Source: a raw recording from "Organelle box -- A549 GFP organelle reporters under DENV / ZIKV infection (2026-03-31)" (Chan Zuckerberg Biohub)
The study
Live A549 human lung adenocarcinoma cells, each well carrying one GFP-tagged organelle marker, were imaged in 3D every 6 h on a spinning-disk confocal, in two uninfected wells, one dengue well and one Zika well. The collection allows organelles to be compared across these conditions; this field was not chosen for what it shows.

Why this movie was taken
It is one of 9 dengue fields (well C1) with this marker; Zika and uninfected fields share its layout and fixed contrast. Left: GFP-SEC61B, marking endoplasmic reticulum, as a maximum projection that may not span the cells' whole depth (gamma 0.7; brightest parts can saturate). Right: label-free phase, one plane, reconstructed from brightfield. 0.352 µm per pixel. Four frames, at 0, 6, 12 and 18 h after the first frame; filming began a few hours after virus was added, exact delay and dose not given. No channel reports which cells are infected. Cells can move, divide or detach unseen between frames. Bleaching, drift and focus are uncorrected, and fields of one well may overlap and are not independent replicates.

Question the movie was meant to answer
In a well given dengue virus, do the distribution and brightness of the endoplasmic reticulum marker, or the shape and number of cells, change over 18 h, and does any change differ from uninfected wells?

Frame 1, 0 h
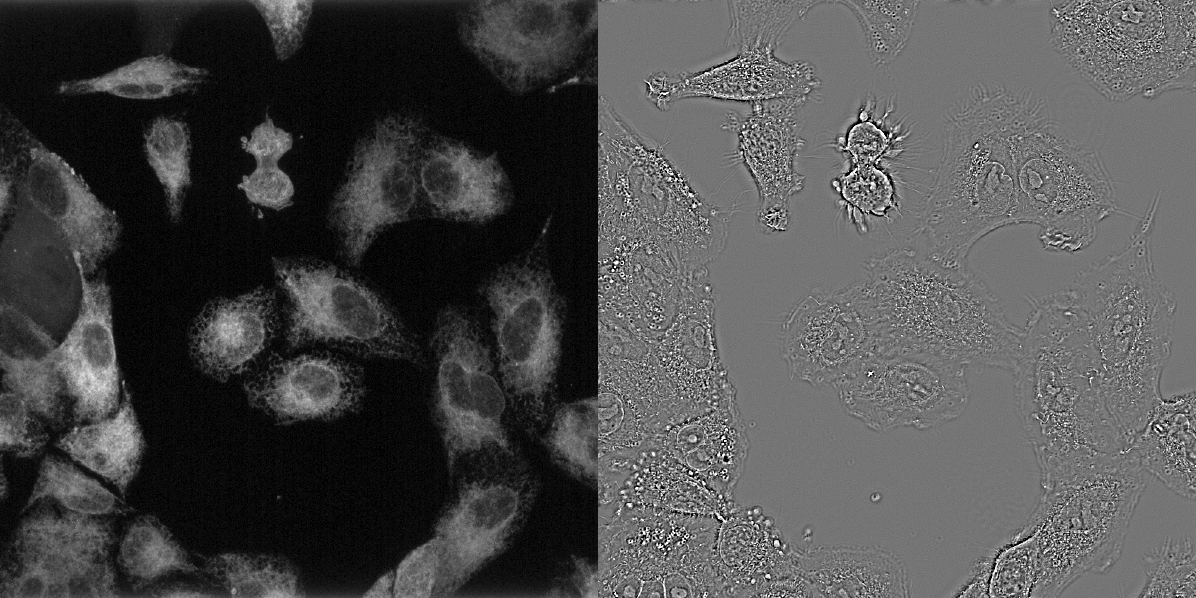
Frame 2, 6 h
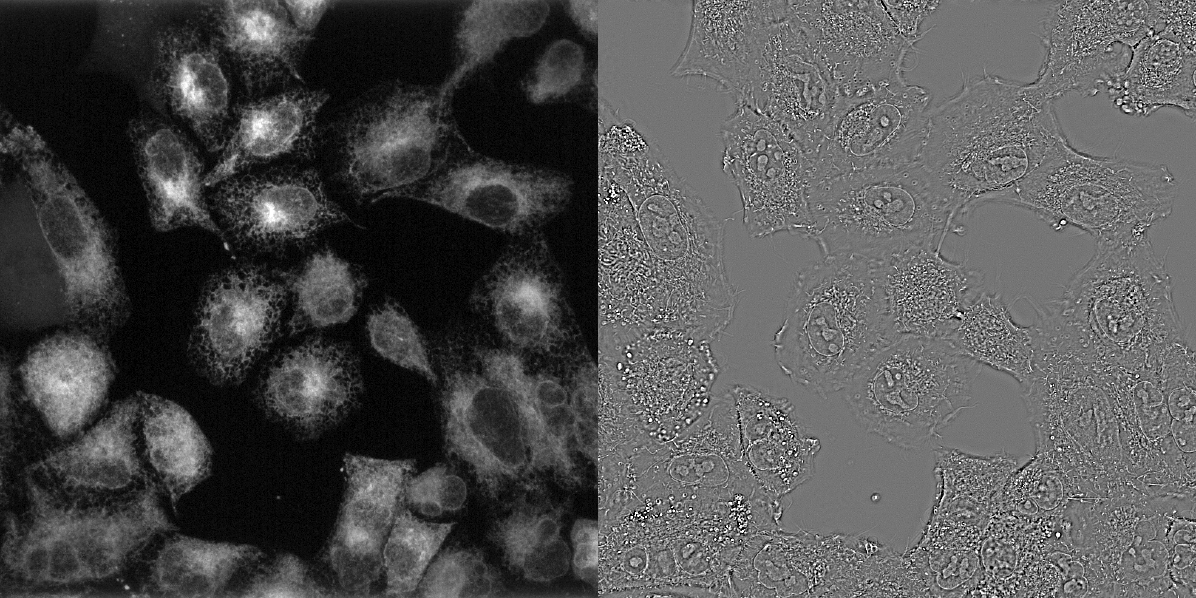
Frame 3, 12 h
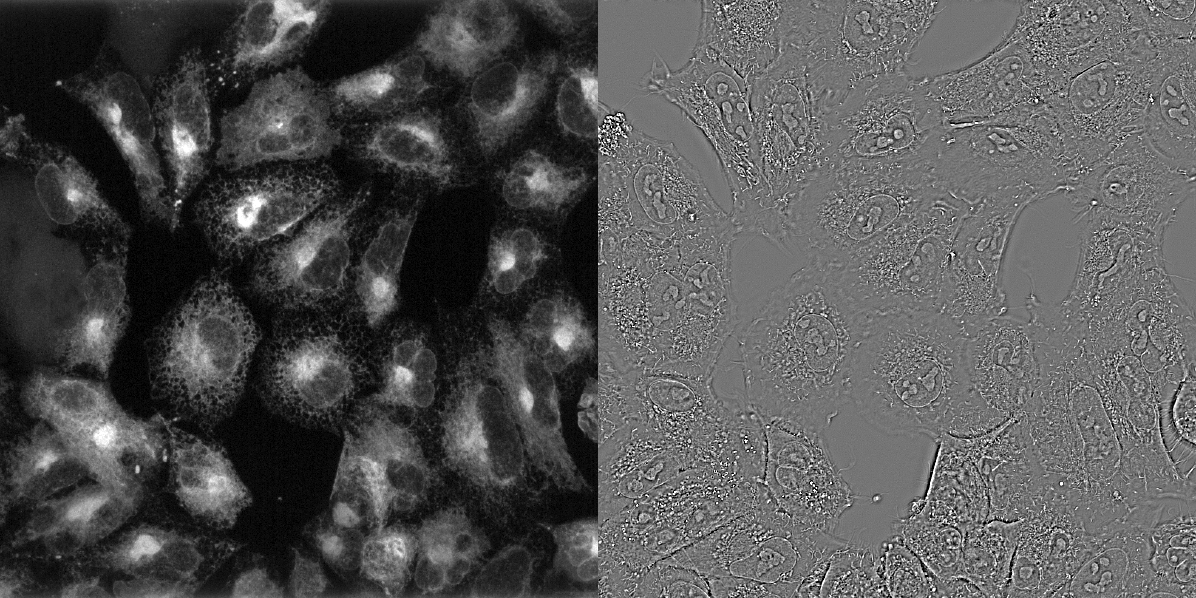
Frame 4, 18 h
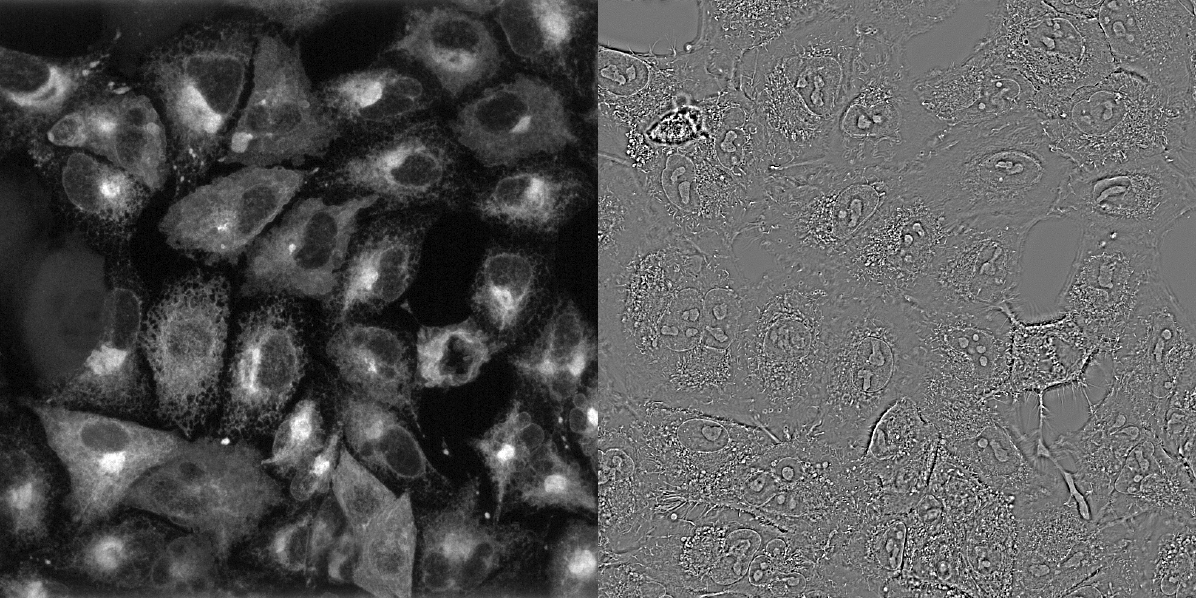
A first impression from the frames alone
ER marker switches from open meshwork with a mass to smooth, even signal in two neighbouring cells. At 12 h both cells had resolvable peripheral tubules and a bright juxtanuclear SEC61B mass, one of them ring-like. At 18 h the tubule pattern is gone, the signal is even up to a ragged edge, the nuclear rim is faint, and the mass is reduced to a small focus. Earlier outlines put total signal nearly unchanged, so the marker was probably redistributed. Steadily growing replication membranes would not predict this loss of the mass. Inference: possible causes are conversion of tubules to sheets or unresolvably dense tubules, late loss of ER shaping, or this tail-anchored protein leaving its normal membrane. The nucleus stays dark, which argues against small, freely diffusing GFP, but not against a cytosolic or plasma-membrane-bound fusion. Loss of focus is an unlikely cause, because neighbouring cells keep sharp meshwork in the same frame.

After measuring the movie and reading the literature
ER marker turns smooth in two neighbouring cells
In a dengue-exposed dish, two neighbouring cells whose internal membrane marker formed a net with a bright clump by the nucleus showed it spread evenly six hours later, with about the same measured signal; one or two other cells in that dish look similar, but infection was not visible and smooth cells also occur without virus.

What the claim needs first: infection staining and a luminal ER marker cannot be had from this record, no blind count was made, and the one automated comparison gave no excess of smooth ER in virus wells (18 h: DENV 0.30, 0.31, 0.22; ZIKV 0.30; uninfected 0.36, 0.36). That map missed the DENV_4 cell, so it is a poor test, but it gives no support to a viral cause.

The ER normally appears here as a peripheral net that thickens toward the nucleus. In 2 of 2 named cells, a net with a bright SEC61B mass at 12 h became even labelling to a ragged edge at 18 h, with small foci left. Phase shows matching nuclei and nucleoli. Projected signal was 1658 and 1688 in one cell, 1201 and 1222 in the other, while mesh contrast fell from 0.363 to 0.181 and 0.276 to 0.179. One outlined neighbour kept 0.287 and 0.277, so the frame did not lose focus. A projection does not measure total protein, saturation lowers the first value, and overlapping layers or a depth change in these cells alone could smooth the image. The neighbour also lost its bright area, so that part is not special.

The nucleus darkened and its rim faded, which speaks against small free GFP; the rim measure is not diagnostic, since smooth uninfected cells score alike.

Elsewhere in the same well, one DENV_4 cell looks smooth and scalloped at 18 h, but its contrast fell only from 0.256 to 0.220 and most bright area stayed (3172 to 2516 px). One DENV_2 cell is probable, with fine mesh and rim left. No switch was tracked in 1 ZIKV field. In 2 uninfected fields I saw no mass-then-smooth cell, unblinded, though smooth cells occur there, and at 0 h in DENV_2.

I favour rearrangement into sheets or unresolvably dense tubules (45%), over ordinary or projected variation (25%), marker leaving the ER (20%), artefact (7%) and soluble fragment (3%). Seen: loss of mesh with similar projected signal. Untested: ER form, mechanism, infection, viral cause.

No paper comes with the record. The nearest opened paper, PMC10754076, shows Zika clusters gathering by the nucleus; dengue raises perinuclear ER signal (PMC9640912); Zika makes dense central tubules (PMC7708840). None describes a later smooth state in the passages read; full texts were not all read, and only open papers were searched. Z-stacks, a luminal marker, infection staining and a blind count would decide.

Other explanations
1. Ordinary variation in thickness, spreading or cell-cycle state, including overlap of layers in the maximum projection (about 25%). For: uninfected smooth cells, and more smooth patches in uninfected fields. Against: outlined areas change little (A -3%, B +13%); the uninfected smooth cells seen lack a preceding bright mass and mostly grade into mesh at the edge (by eye).
2. Marker leaves the ER for cytosol or plasma membrane (about 20%). For: even to the edge, rim lost, nucleus darker. Against: small foci remain; the DENV_2 smooth cell keeps a rim (1.36) and fine mesh. Not excluded.
3. Focus, depth, bleaching, display or saturation artefact (about 7%). Against: sharp neighbours, signal not lost. These exclude a frame-wide focus loss, not a cell-specific depth change.
4. Protease-cut soluble GFP (about 3%). Against: nucleus gets darker, whereas a small free fragment should enter it (established knowledge). FlavER's cut reporter reaches the nucleus (PMC9640912), but it carries an NLS, so the comparison is imperfect.

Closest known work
Nearest: PMC10754076 (passages opened): live super-resolution; ZIKV replication clusters merge and converge by the nucleus, holding about 50% of the ER. Same: juxtanuclear gathering. Left as new: a later smooth state, not described in the passages read.
PMC7708840 (passages opened): Sec61beta-GFP and luminal marker in ZIKV-infected U87 cells, dense perinuclear tubular matrix. Same: marker, dense tubules. Differs: central, fixed at 48 h, little change in peripheral volume or density.
PMC9640912 (part opened): 20 h live DENV imaging, perinuclear ER signal rises. Differs: luminal KDEL marker; no smooth switch in the text read.
PMC13577408 (passages opened): A549; depleting ATL2 and ATL3 impairs ER branching. Differs: genetic depletion, not infection.
PMC5021524 (abstract only): atlastin needed to maintain the network.

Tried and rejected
Smooth-patch map: finds A and B but does not outline the DENV_4 cell (too bright for the band) and marks many uninfected cells, so its positive control is only partly met; 18 h patches DENV 18, 17, 15, ZIKV 9, uninfected 23, 20. Main field was as smooth at 0 h (0.335) as at 18 h (0.302).
Field-wide contrast: low-contrast fraction at 18 h DENV 0.126, 0.148, 0.067; ZIKV 0.102; uninfected 0.159, 0.190; confounded by very dim even cells.
Nuclear rim: the DENV_4 cell was already nearly rimless at 12 h (1.14); smooth uninfected cells 1.1-1.2; a smooth main-field cell with a faint visible rim scored 0.99; not diagnostic.
Not done: blind count, cell denominators, measurement of the masses across wells. ZIKV_3, DENV_0 and two uninfected fields not opened (limit of 5).

